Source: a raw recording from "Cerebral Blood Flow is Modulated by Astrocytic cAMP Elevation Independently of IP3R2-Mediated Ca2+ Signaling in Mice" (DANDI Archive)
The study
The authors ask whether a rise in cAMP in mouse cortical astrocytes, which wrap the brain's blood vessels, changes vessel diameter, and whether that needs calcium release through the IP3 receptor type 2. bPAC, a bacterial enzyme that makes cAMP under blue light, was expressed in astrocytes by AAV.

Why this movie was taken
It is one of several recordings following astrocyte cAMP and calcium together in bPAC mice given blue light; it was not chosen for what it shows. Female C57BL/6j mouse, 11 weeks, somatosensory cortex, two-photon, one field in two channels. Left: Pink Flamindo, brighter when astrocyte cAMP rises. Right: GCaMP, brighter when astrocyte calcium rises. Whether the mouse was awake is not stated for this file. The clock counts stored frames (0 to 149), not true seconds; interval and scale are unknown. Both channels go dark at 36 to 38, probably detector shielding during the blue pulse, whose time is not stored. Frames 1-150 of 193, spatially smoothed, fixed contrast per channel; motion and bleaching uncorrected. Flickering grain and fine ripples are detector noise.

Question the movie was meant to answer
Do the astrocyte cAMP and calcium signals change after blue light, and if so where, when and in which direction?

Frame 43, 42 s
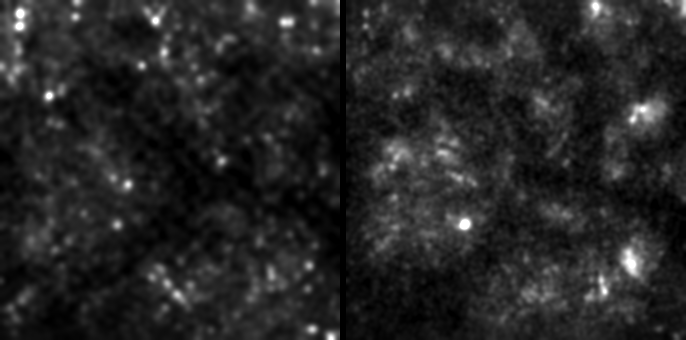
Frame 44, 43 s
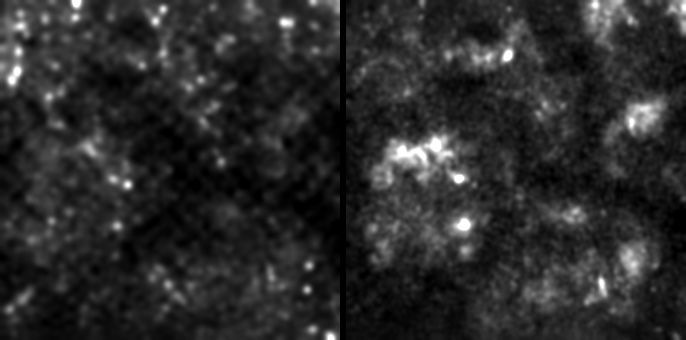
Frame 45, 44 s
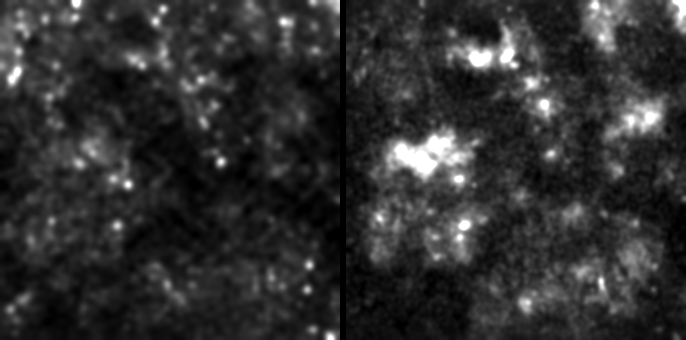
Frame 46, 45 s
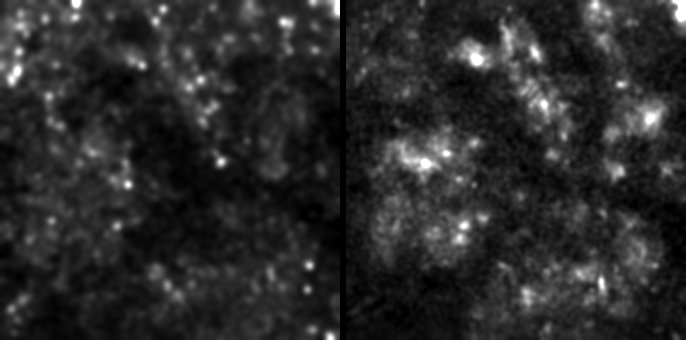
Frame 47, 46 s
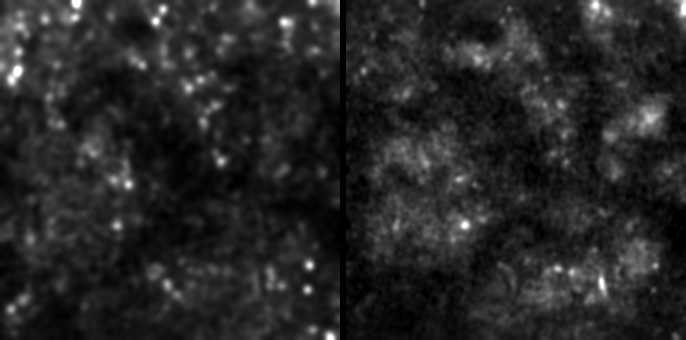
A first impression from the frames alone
One brief calcium burst in separate territories a few frames after the dark gap, staggered without a connecting front. Seen: within about three stored frames the upper left arbor, the process near the top, the central border, the compact patch and the upper right corner all brighten, with dimmer tissue between them. The left arbor is strong at 43 s, the border joins at 44 s, and the border and corner are still raised at 45 s as the left arbor clears. Nothing comparable occurs in the rest of the clip. Inference: separate hot spots reaching threshold under a shared drive (bPAC cAMP, noradrenaline, or a reaction to light) fit better than one cell-to-cell wave. A wave faster than the frame interval is not excluded.

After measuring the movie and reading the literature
Delayed astrocyte calcium burst, no clear cAMP rise
In one recording, several separate astrocyte areas brightened with calcium in a brief burst a few frames after the blue-light gap, with no simple spreading front and no lasting cAMP rise detected; its cause was not tested, but a startle or arousal response is the likeliest.

Not testable here: cause. No adrenergic block, sham shutter, light-off trial, knockout or behaviour record was available, and the source paper could not be opened.

Seen: in this one movie, several astrocyte areas share one calcium burst after the dark gap. Field GCaMP reaches +76 % at frame 45, falls to baseline within four frames, and later never exceeds +2 %. Of 37 sites, 24 peak in frame 45, 8 in 46 and 5 in 43. The left arbor is still +97 % at 45 s, so it had not cleared as the first reader wrote. Movement is at most 0.3 px, and smoothing or display scaling cannot create such a transient.

The stagger exceeds timing noise: half-rise SD is 0.71 frame in the 26 reliable sites. No simple radial front was detected (rho 0.49, p 0.09), but the test loses power if sites scatter by half a frame or more. 'No front' should be read at that strength, and a front faster than a frame is not excluded. That sites reach a threshold is untested.

A burst after the gap occurs in 5 of 5 bPAC two-photon movies; the other four peak within 2 frames of the first bright frame, this one 6 frames later. Smaller later events occur in 2 of 5. Only this movie clearly lacks a sustained cAMP rise: corrected red is -1.8 % in frames 47-52 and +0.5 % in 52-62, inside or just below the null range, against +8.0 and +7.1 % in 342, the same field. The red flash at the burst copies the GCaMP map, as bleed-through would. Global bPAC-made cAMP is therefore a weak explanation for this burst. A small or local rise remains possible.

One of one bPAC-negative awake control also surges about 5 s after light, although with a different microscope and indicator. Brief startle raises astrocyte calcium without detectable cAMP (PMC6981284); opsin-negative awake mice respond to cortical LED light (PMC10487464); and synchronised surges without a travelling wave are known (PMC4804173).

I favour light- or shutter-evoked arousal, about 55 %. Against it, calcium was already 6-9 % up in frames 33-36, before the gap, so a burst unrelated to the light keeps about 22 %. Wakefulness, light dose and interval are unknown.

What is left as new is small: two trials in one field, with and without a cAMP rise, with calcium in both and a weakly shared site order (rho 0.43). Repeated pulses, sham shutter closures and prazosin would test it.

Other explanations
1. Spontaneous or arousal-linked burst not caused by the light (about 22 %). For: calcium rises slightly before the gap, the burst is late, and 2 of 5 movies have later smaller events. Against: 5 of 5 two-photon movies have their largest burst within 6 frames after the first bright frame. For this one late burst, chance is not excluded.
2. bPAC-made cAMP triggers it (about 12 %). For: it follows the gap; 342 has both a cAMP rise and a larger, prompt burst; local or small cAMP changes would be missed. Against: no sustained sensor rise here; the bPAC-negative control also surges.
3. Direct light or heat effect on astrocytes (about 6 %). Against: blue light gave no end-foot calcium rise in naive mice (PMC5290324).
4. One cell-to-cell front (about 4 %). For: radial fit p 0.09 in reliable sites and weak test power if sites scatter by half a frame or more. Against: no significant dependence on distance from the first site (rho 0.32, p 0.11; -0.13, p 0.44).
5. Motion, focus or shutter artefact (about 1 %). Against: shifts at most 0.3 px, detectors recovered several frames earlier.

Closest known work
Nearest for the seen pattern: PMC4804173 (opened): astrocyte surges under tDCS were 'synchronized within several seconds, travelling wave propagation was not observed', and were prazosin- and IP3R2-dependent. Same: near-synchronous multi-cell burst without a front. Differs: tDCS, urethane, no cAMP channel.
Nearest for calcium without cAMP: PMC6981284 (opened): air puff or 3-5 s noradrenaline-axon stimulation raised GCaMP but not Pink Flamindo; prazosin blocked the calcium. Differs: no bPAC.
What is left as new: only the paired same-field trials, one with and one without a cAMP rise.
PMC10487464 (opened): opsin-negative awake mice dilated arterioles to a cortical LED, attributed to seeing it and startle; its two-photon setup blocks the PMTs with a shutter during light. Differs: readout is vessels.
PMC10278990 (opened): in running, calcium starts in distal processes, then soma.
PMC5290324 (opened): light gave no astrocyte calcium rise in naive mice; this differs from the control movie here.
PMC4169180 (opened): cultured astrocytes; light-driven calcium is largely autocrine ATP, and cAMP may cross-activate PLC.
PMC7947346 (opened): review, repeats the air-puff result.

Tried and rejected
Radial and planar front fits: not significant, but of limited power with scattered sites. Block-based first site: noise-driven, so segmented sites were used; 11 of 37 of these failed the reliability cut. Red change at the burst as a cAMP rise: bleed-through-like. Red dip at frame 43: probably detector ripple, not verified. The first-frame red jump in 342 (+22 % corrected) as purely cAMP: not certain, as light may brighten the sensor. An earlier statement that no movie has other calcium events was too strong and is withdrawn (342 and 351 do). One script failed and was rerun.
Processing: the clip is a display-scaled, spatially smoothed 8-bit excerpt (frames 1-150 of 193). Smoothing could join neighbouring sites but not create a 76 % transient; any averaging before storage could hide a fast front; events in the 43 frames left out were not seen.

